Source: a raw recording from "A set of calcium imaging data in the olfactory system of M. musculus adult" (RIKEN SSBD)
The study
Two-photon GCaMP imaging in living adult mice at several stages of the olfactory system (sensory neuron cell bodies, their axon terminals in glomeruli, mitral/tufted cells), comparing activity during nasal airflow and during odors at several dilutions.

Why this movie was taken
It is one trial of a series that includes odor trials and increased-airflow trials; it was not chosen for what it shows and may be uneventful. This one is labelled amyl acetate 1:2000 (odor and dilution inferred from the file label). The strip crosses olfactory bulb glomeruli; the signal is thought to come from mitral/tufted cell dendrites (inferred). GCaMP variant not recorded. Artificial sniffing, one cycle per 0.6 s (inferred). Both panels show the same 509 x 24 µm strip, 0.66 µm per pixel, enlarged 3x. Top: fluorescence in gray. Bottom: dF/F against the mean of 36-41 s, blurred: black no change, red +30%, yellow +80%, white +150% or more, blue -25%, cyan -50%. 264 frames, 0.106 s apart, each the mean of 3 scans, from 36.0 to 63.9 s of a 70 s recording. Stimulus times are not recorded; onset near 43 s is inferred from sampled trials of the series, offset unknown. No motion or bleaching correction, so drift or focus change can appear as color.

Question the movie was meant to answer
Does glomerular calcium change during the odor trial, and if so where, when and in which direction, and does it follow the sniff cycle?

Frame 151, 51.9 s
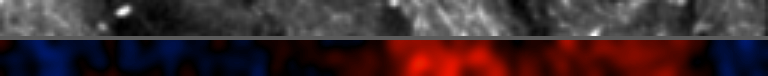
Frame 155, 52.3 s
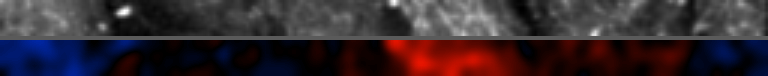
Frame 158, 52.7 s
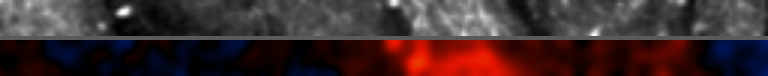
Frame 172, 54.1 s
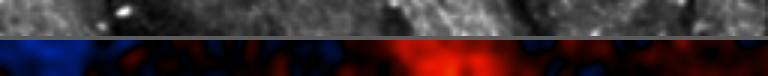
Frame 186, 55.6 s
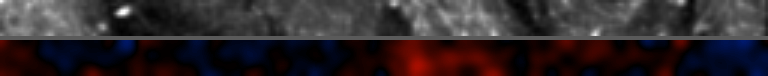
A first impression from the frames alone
The odor plateau may contain two dendritic subcompartments, one phasic and one more sustained. In surges (43.5-44.8, 53.5 and 55.1 s) the strongest signal lies in two zones, one at the near edge and one at the bright crossing streaks, with a weaker area between. At 54.1-54.2 s, in the low phase, both zones and the edge body weaken and the area between them becomes the strongest part. By 55.1 s the flanking zones lead again. A uniform gain change would scale the pattern, not reorder it. Inference: different mitral and tufted dendrites, or axon-terminal domains, in one glomerulus have different sniff coupling or adaptation; two partly overlapping glomeruli are also possible. The notes follow mainly the strongest streaks and would miss this.

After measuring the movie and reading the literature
One dendrite-like streak lags its neighbors during odor
In one odor trial in one mouse, a dendrite-like streak inside what looks like a single odor-processing unit of the olfactory bulb peaked a little later than the areas around it in 16 of 19 sniffs (about 70 thousandths of a second on average), which was not seen in the one airflow trial of the same spot.

Limits first. This is one odor trial of one strip, without a repeat, depth data or labelled cells, and one test went against part of the reading.

A glomerulus is where sensory axons of one receptor type meet the dendritic tufts of a small set of output neurons, the mitral and tufted cells. These sister cells share input but need not fire together. The first reader suspected that two bright zones and the area between them behave differently during odor.

The reordering is in the pixels. At 54.1 s, in the low phase of a sniff, the area between reaches dF/F 0.50 against 0.41 and 0.38 in the flanks; a sniff earlier and later the flanks lead or the near-edge zone does. The complete flip is rare, 3 of 83 plateau frames, and the color scale exaggerates it.

The firmest result is timing. A diagonal streak in the middle area lags the near-edge zone by 41 degrees, 68 ms, in 16 of 19 cycles (CI 19-63 degrees). The two flanks agree within 4 degrees. Choosing the position on half the cycles finds the same streak and gives 34 and 41 degrees in the other half, in 15 of 19 held-out cycles; corrected for position p is 0.0037. Removing lateral shift and a focus proxy leaves 34 degrees.

The slow ratio change is weaker evidence than it looked. The streak-to-zone ratios rise through the odor, but at matched zone level the streak is about as bright early as late (0.51 and 0.49; only 3 early frames). A compressive response would do this without separate adaptation. It would not give a lag. No one curve fits both trials, since at the same zone level the streak is 0.42 in odor and 0.17 in airflow.

In the airflow trial the lag is 3 degrees, CI -14 to 20, 11 of 19 cycles. A fixed slow filter predicts about 39. The direct odor-air difference is modest, 29 degrees with CI 3-53. The lag also spreads left of the streak.

Could processing make it? Three-scan averaging and excerpting treat all zones alike, and spatial smoothing would shrink a lag (inference). Two-photon axial blur could mix in an unseen glomerulus, and that is not excluded.

Mechanism is untested. I infer different sister dendrites, about 0.5. 'Phasic versus sustained' is half right: the streak follows the sniff, later and with less range. The nearest paper opened, PMC6597857, reports 123 ms SD in time to peak among sister tufted cell bodies. New here is only seeing it between processes of one tuft, in odor and not airflow.

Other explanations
1. Two overlapping glomeruli, or a process from another glomerulus or depth (about 0.25). FOR: strip 24 um high, no z-stack, two-photon axial blur. AGAINST: adding the visible right neighbour gives the wrong phase sign (it leads A by 101 deg; left leads by 36 deg); half-rise within 0.03 s of A, B and S. Not excluded.
2. Compressive calcium or indicator response in the streak alone (about 0.15 as the whole story). FOR: explains the slow ratio change and some of the flips. AGAINST: a static curve gives no lag, and at A 0.5-0.7 S is 0.42 in odor but 0.17 in airflow (31 and 11 frames), so no single curve fits both trials.
3. Slow calcium handling, a fixed low-pass (about 0.05). A 0.3 s filter of A would give 43 deg in odor but also 39 deg in airflow, where 3 is measured; fall is not later (55.71 vs 55.68 s). A filter that depends on level or stimulus remains possible.
4. Movement or focus (under 0.05). Predicted streak modulation 0.003 against 0.045. S-A correlates with x shift at 0.38 in one estimate and 0.23 in another; removing x, y and focus proxies leaves 34 deg.
5. Noise, saturation, color scale (under 0.05). No clipping in A, B, M in frames 143-186. Onset clipping (12-17% of A and B pixels) hides some of their peak. The color scale exaggerates the flip.

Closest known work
Nearest, PMC6597857 (opened): two-photon GCaMP6f with artificial inhalation in mice. SAME: sister tufted cells of one glomerulus differ in inhalation-linked timing (SD of time to peak 123 +-20 ms, onset latency 45 +-9 ms), the size seen here. It says mitral-tufted latency differences seen in air by others disappear during odor, the opposite direction to this movie. DIFFERS: somata, 0.25 Hz inhalation. LEFT AS NEW: timing differences seen between processes inside the tuft, at 1.67 Hz, in an odor trial and not in an airflow trial.
PMC5890244 (opened): sister cells of the M72 glomerulus have diverse, odor-dependent timing, uniform for the strongest ligand. DIFFERS: spikes, awake, no tuft imaging.
PMC8059884 (passages read): glutamate input to tufts differs in sniff coupling and adaptation across glomeruli and odors; per glomerulus in the passages read.
PMC8270923 (passages read): two activity patterns in one glomerulus. DIFFERS: larval frog, receptor axons, sensitivity and not sniff phase.
PMC6397951 (not opened; abstract start only): narrow onset latencies of juxtaglomerular cells.

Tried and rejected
Separate slow adaptation of the streak: withdrawn, matched-level S barely differs early and late. Uniform gain change: rejected, ratios and phases differ. One static curve for both trials: rejected. Fixed low-pass: rejected. Movement and focus: lag remains. Additive bleed from visible neighbours: wrong phase sign. Saturation and gamma: order and lag remain. Pure 'sustained' compartment: rejected.
Same selection test on the airflow trial: picks other positions, held-out lag 11-12 deg, 7 of 9 and 5 of 10 cycles, corrected p 0.16. Baseline tuft phase: not testable, no dominant 1.67 Hz peak in A, B or M at 36-43 s. NMF was not run; PCA was. Unblurred raw data are not available.

